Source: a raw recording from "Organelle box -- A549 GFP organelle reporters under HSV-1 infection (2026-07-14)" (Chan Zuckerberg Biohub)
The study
Live A549 human lung adenocarcinoma cells, each well carrying one of six GFP-tagged organelle markers, are left uninfected or infected with mCherry-tagged herpes simplex virus 1 (HSV-1) at MOI 3 and filmed on a spinning-disk confocal.

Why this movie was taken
It is one uninfected control field, from well B5, among 18 control and 32 infected fields filmed with this marker. Nobody chose it for what it shows. Top left: GFP-tagged PNPLA2, a marker for lipid droplets, as a maximum projection that may not span the cells' whole depth. Top right: label-free phase, one plane. Bottom left: the virus's mCherry channel, one plane; no virus was added here. Bottom right: Hoechst (DNA), one plane, so nuclei may be out of focus. Seven frames, at 0, 3, 6, 9, 12, 15 and 18 h after virus was added to the infected wells; 0.351 µm per pixel. Cells can move, divide or detach unseen between frames. Fluorescence has gamma 0.7 and fixed contrast; the brightest parts can saturate. Bleaching, drift and focus are not corrected. Fields of one well may overlap and are not independent replicates.

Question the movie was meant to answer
Without virus, what do the PNPLA2 signal, the cells and their nuclei do over 18 h, as a baseline for the infected wells?

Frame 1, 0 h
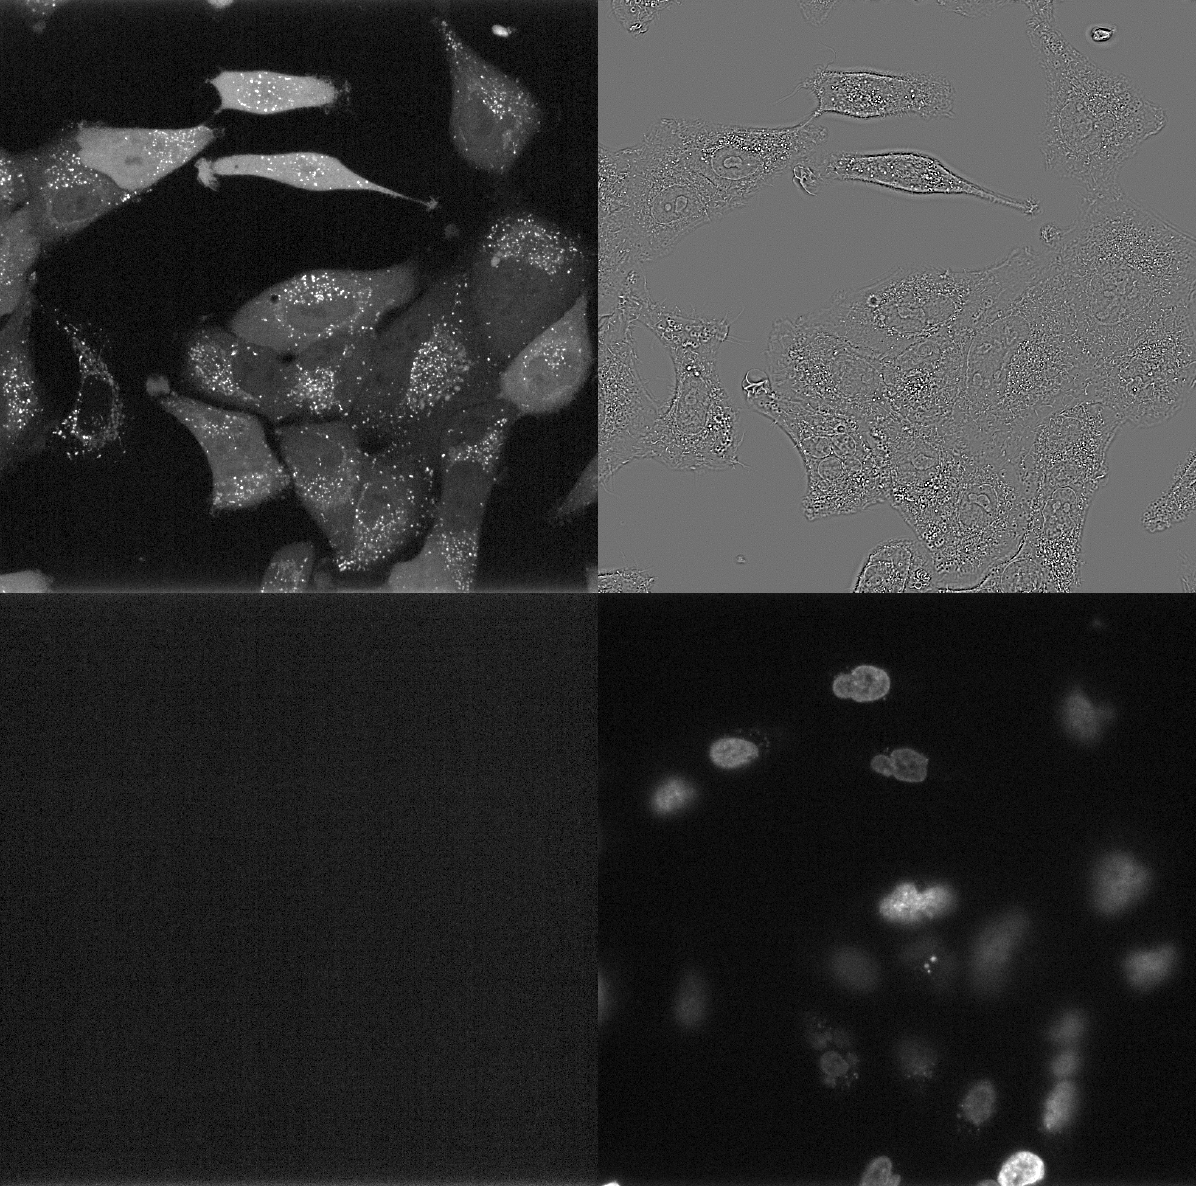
These A549 cells, an alveolar type II-like carcinoma line, store neutral lipid in droplets and draw on it for fuel and membrane building. PNPLA2 (ATGL) is the lipase that starts this breakdown: on the droplet surface it cuts the first fatty acid from triglyceride, helped by the coactivator ABHD5 and restrained by G0S2. Its GFP signal therefore reports where the enzyme is, not how much lipid remains or how fast it is being used, and extra lipase could itself shrink the stores. The uninfected field will show how much this pattern, cell shape and nuclei drift without HSV-1.

At the start, PNPLA2 is split between a diffuse cytoplasmic pool and many small puncta, probably droplets, clustered around or beside nuclei. Diffuse levels differ widely between neighbours, presumably reflecting expression and cell thickness; one cell at the left has bright puncta and thread-like signal but almost no diffuse pool, so not all its signal need be droplets.

The cells are attached and subconfluent: a flat, contacting island plus narrow, thicker cells with trailing processes suggesting migration. Several nuclei are lobed, and one cell in the island has a cluster of small DNA bodies, suggesting micronucleation or fragmentation before any virus effect. No cell is clearly in mitosis, and the mCherry channel shows only background.

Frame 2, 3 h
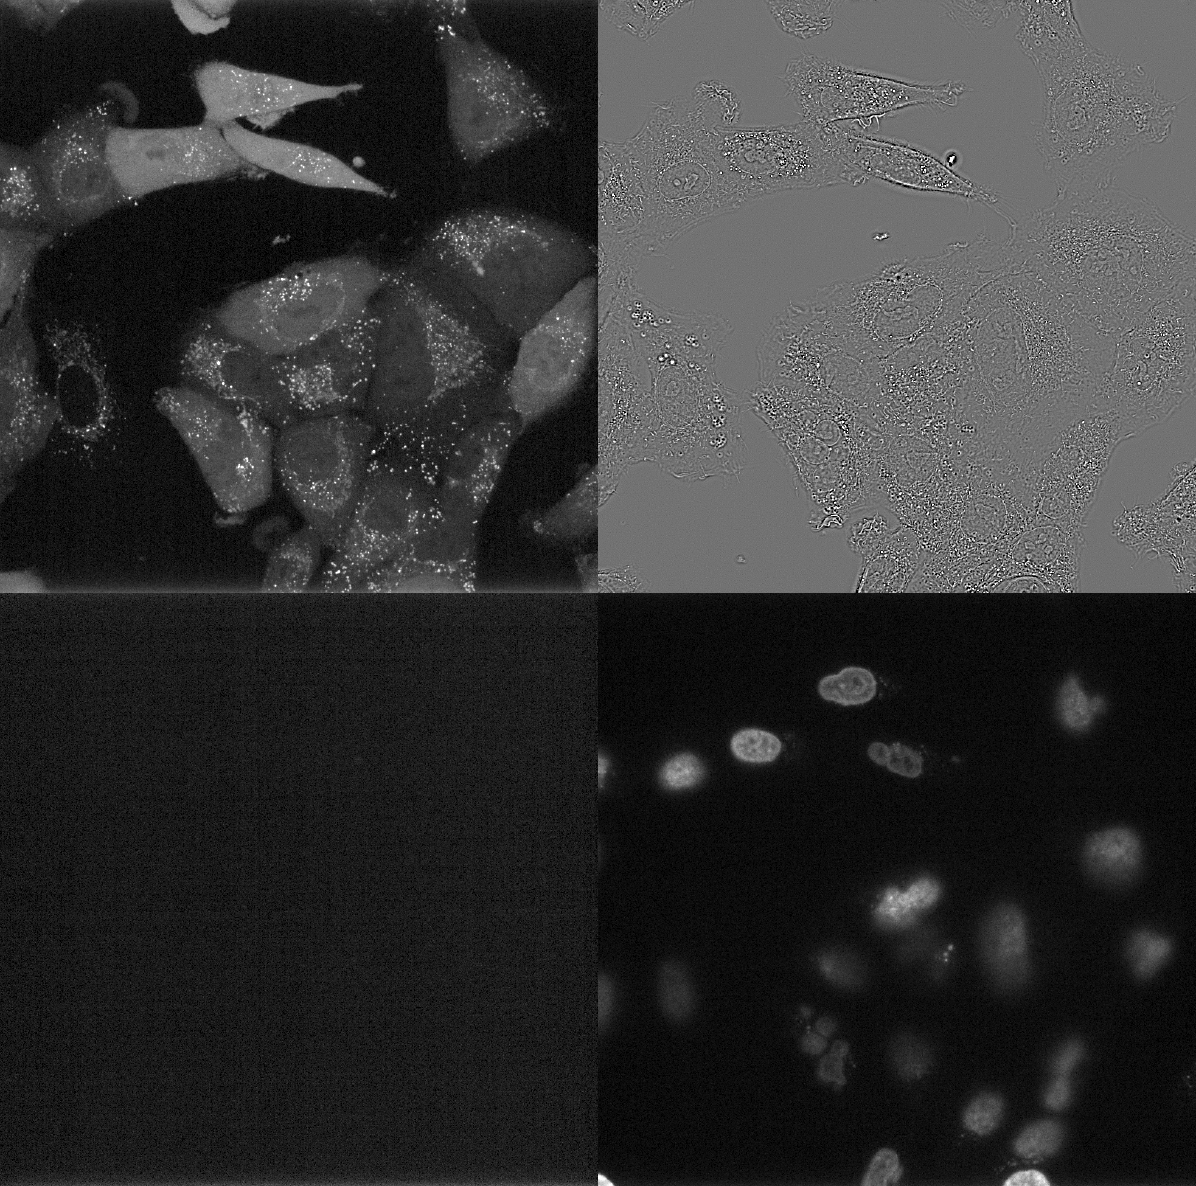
Over these 3 h the uninfected cells keep migrating and rearranging their PNPLA2-marked organelles, with no division evident. The upper narrow cell now has a broad end toward the left-hand group and a tapering tail behind; the lower one has shortened its long tail and lost its ruffled opposite end. A bright neighbour has advanced to meet them, its nucleus shifting about 8 µm.

PNPLA2 puncta dim in both narrow cells and are clearly fewer in the lower one. The island's puncta dim too: in the largest cell the brightest lose about 40% as its compact cluster becomes a looser crescent beside the nucleus, while other puncta scatter through thin cytoplasm nearby. Across the field the brightest puncta fall by about a fifth and the diffuse pool by about a tenth, with puncta no blurrier. Droplet use, lipase leaving droplets or droplets shrinking could add to any bleaching. Droplet movement often depends on microtubules (PMC3692517), though spreading also redistributes them.

The cell with fragmented DNA stays attached, its DNA bodies more clearly separated, favouring a viable multi-micronucleated cell over apoptosis. Other nuclei keep their lobed shapes, and mCherry stays at background.

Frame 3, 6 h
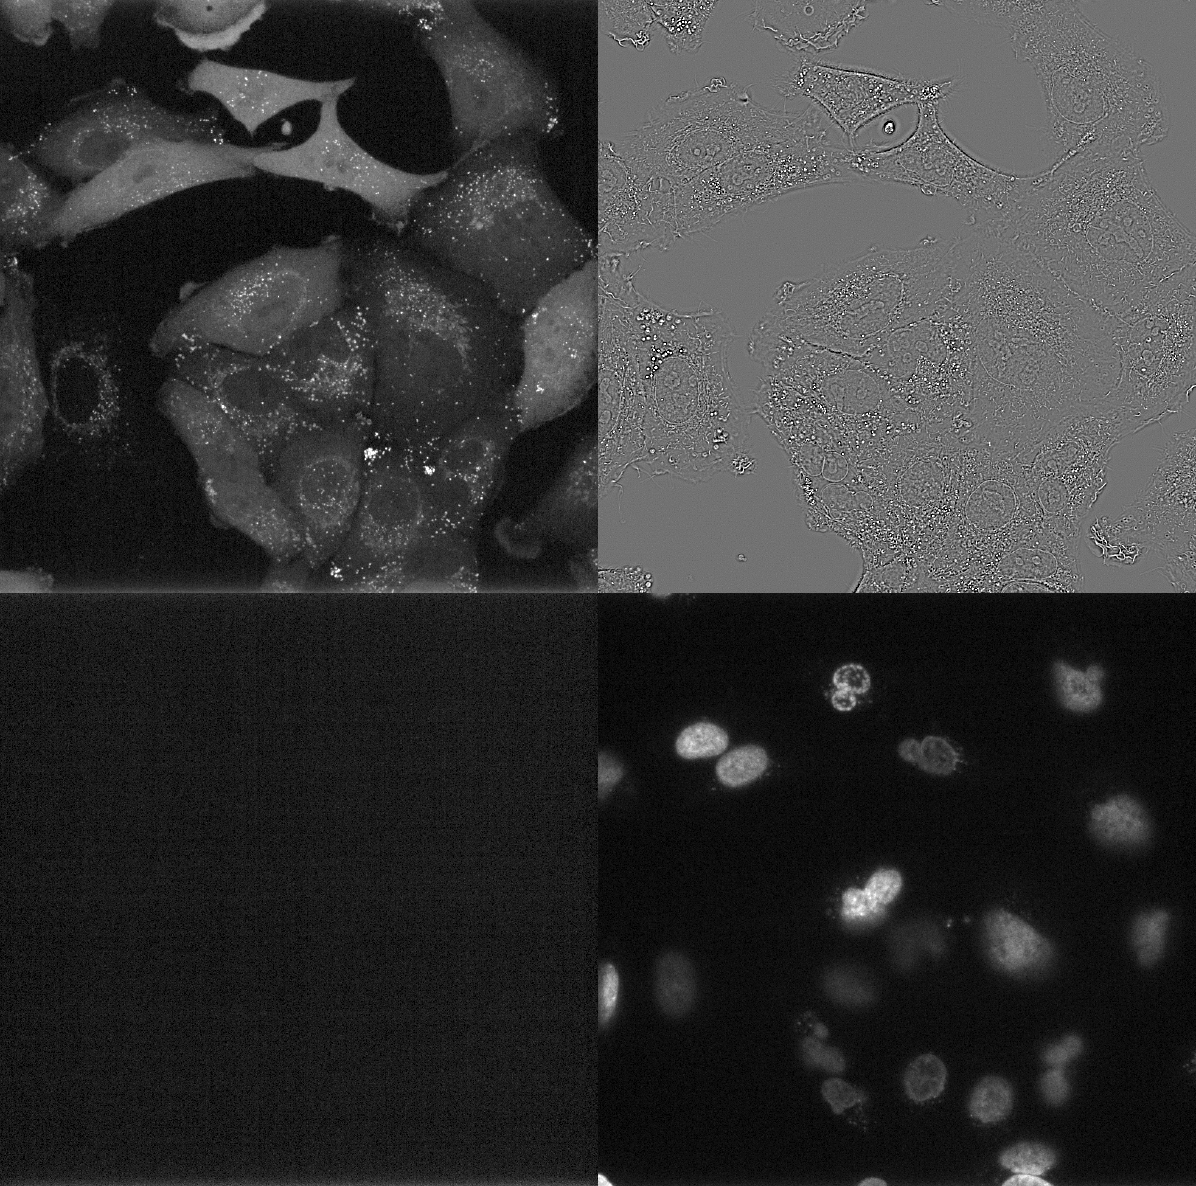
The uninfected cells are still moving and rebuilding their contacts. The lower narrow cell has spread into a three-armed shape that reaches both the upper cell and the island, its nucleus shifting about 12 µm. The bright neighbour has stretched along the underside of its dimmer partner. Opposing protrusions and adhesions probably pull these shapes out. No division is evident.

In the island's thin cytoplasm, scattered PNPLA2 puncta have given way to a few compact, very bright clumps. Gathering of droplets by transport or local retraction is likely, though lysosomal accumulation is possible. Elsewhere puncta are mostly dimmer: the brightest lose about a sixth, while the diffuse pool barely changes and puncta look no blurrier. That makes bleaching or focus alone a weaker explanation and leaves room for lipolysis or lipase leaving droplets, although newly made protein could hide bleaching in the diffuse pool.

The upper narrow cell's lobed nucleus is now two rounded bodies with DNA in a clumped rim. Early mitotic condensation or apoptotic chromatin collapse could explain this; the cell is still attached, without clear blebbing. Without virus, such margination cannot by itself indicate HSV-1. In the multi-micronucleated cell, still attached and elongated, the DNA bodies have parted into two groups without condensing.

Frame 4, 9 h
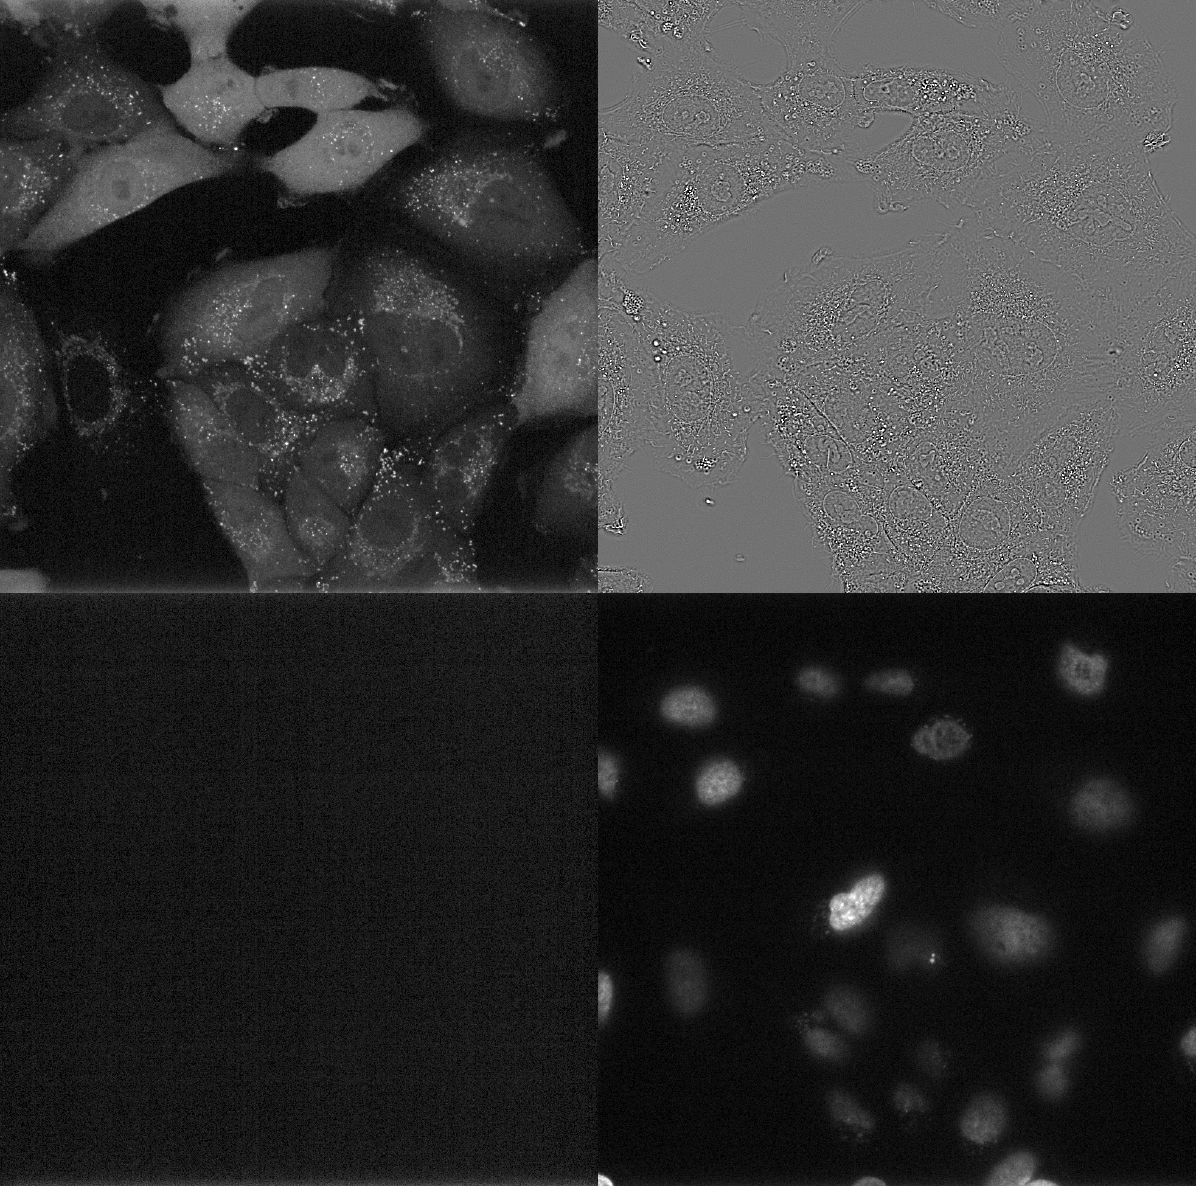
The uninfected population is proliferating. The upper narrow cell has probably divided: its paired, rim-condensed nuclear bodies are gone, and two adjoining cells now each hold one small, smoothly stained nucleus about 26 µm apart. This favours mitotic condensation over apoptotic collapse at 6 h, though mitosis itself fell between frames. In the lower island, one cell with a single textured nucleus is now two cells with small nuclei and a boundary between them, probably a second division. The multi-micronucleated cell is also crossed by a new boundary, with DNA on both sides. Its DNA had already parted into two groups at 6 h without condensing, so late separation of sister cells, or an overlap hidden until now, fits better than a fresh mitosis.

The bright PNPLA2 clumps have given way to scattered, large puncta, so clustering looks reversible, unless the clumps left the field. Puncta form a tighter crescent beside the largest cell's nucleus and border its left-hand neighbour's, but those in both cells are dimmer than at 6 h, so they have regrouped rather than recovered. Transport toward the cell centre could do this while droplets lose lipase or shrink. mCherry stays at background.

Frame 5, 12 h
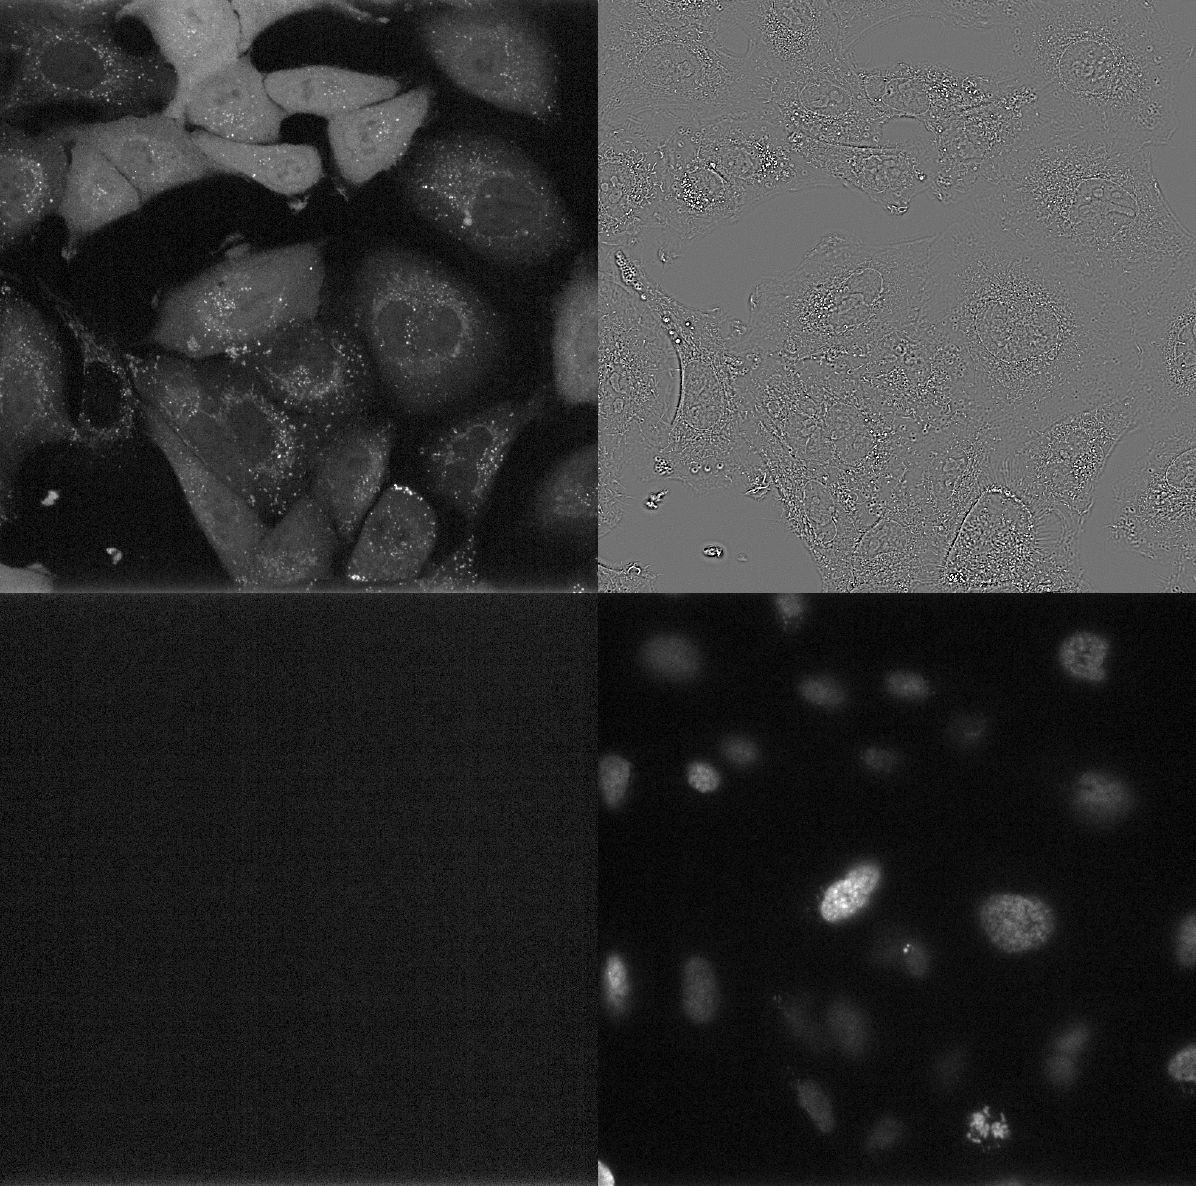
The uninfected cells keep dividing, and one is now probably caught in mitosis. In the lower island, a flat cell has rounded up, its DNA has condensed into separate clumps, and diffuse PNPLA2 fills the former nuclear shadow, consistent with nuclear envelope breakdown. Scattered clumps without a plate suggest prometaphase or disordered chromosomes; the smooth, unblebbed outline argues against apoptosis. Its brightest PNPLA2 puncta gather at two opposite edges. Large puncta already lay near one of these margins at 9 h, so rounding may have drawn in a peripheral group rather than a spindle pushing droplets outward.

Two other divisions probably finished unseen: the bright three-armed cell and the bright upper-left cell have each been replaced by adjoining cells with smaller nuclei. The three-armed cell's DNA at 9 h had the same even, thin-rimmed texture as at 0 h, so its prophase was not caught.

In the largest cell, the crescent has loosened into a perinuclear ring, with a row of puncta crossing the nucleus, perhaps in a surface groove. The two halves of the multi-micronucleated cell are now distinct neighbours, each with one nucleus, lying side by side along a long shared boundary. mCherry remains at background.

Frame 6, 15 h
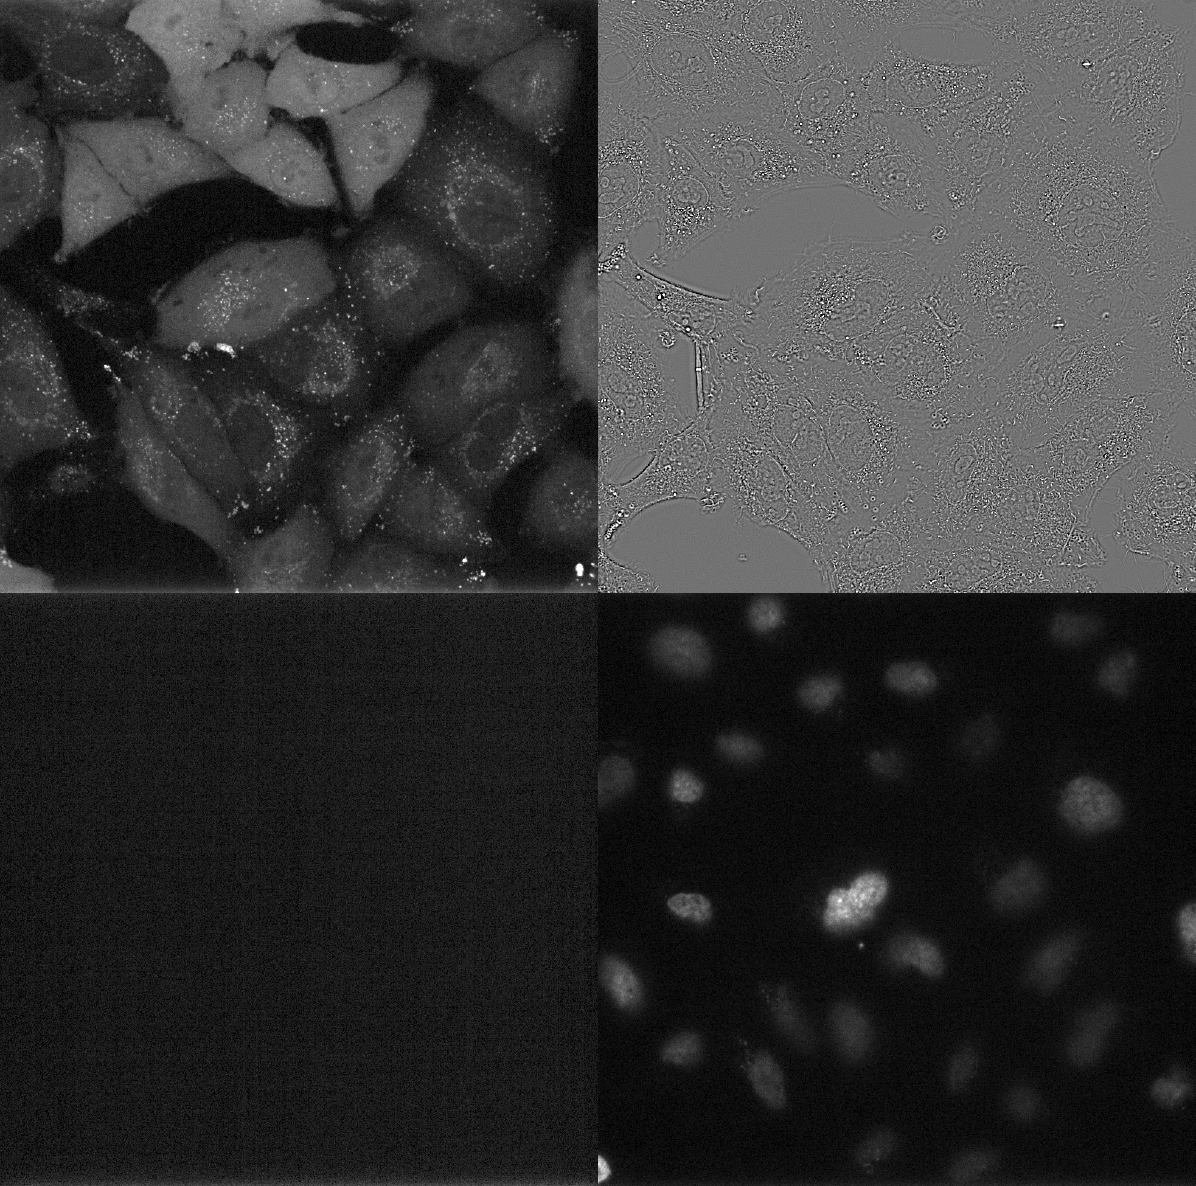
The uninfected cells are dividing at their fastest pace so far, and up to four probably finished between frames. The rounded cell with clumped DNA has been replaced by two flat cells with smooth nuclei, so its condensation was mitotic rather than apoptotic. The largest cell has become two, with nuclei about 29 µm apart, and the cell near the upper right likewise has a new internal boundary and a nucleus on each side. The sparse, thread-like PNPLA2 cell at the left also seems to have divided: two small nuclei now lie about 50 µm apart. A taut strand about 25 µm long between the bodies may be an unsevered intercellular bridge, or a stretched cell margin, since this cell already had a taut edge nearby at 12 h.

Both daughters of the largest cell carry PNPLA2 puncta, gathered beside the nucleus, so the organelles were shared; their positions during that mitosis fell between frames. The bright cell with the lobed nucleus has not divided, although large PNPLA2-bright clumps now sit along its lower edge. In the lower island, a nucleus that was clearly two-lobed at 12 h now has a nearly single, elongated outline in a cell that has not divided. mCherry stays at background.

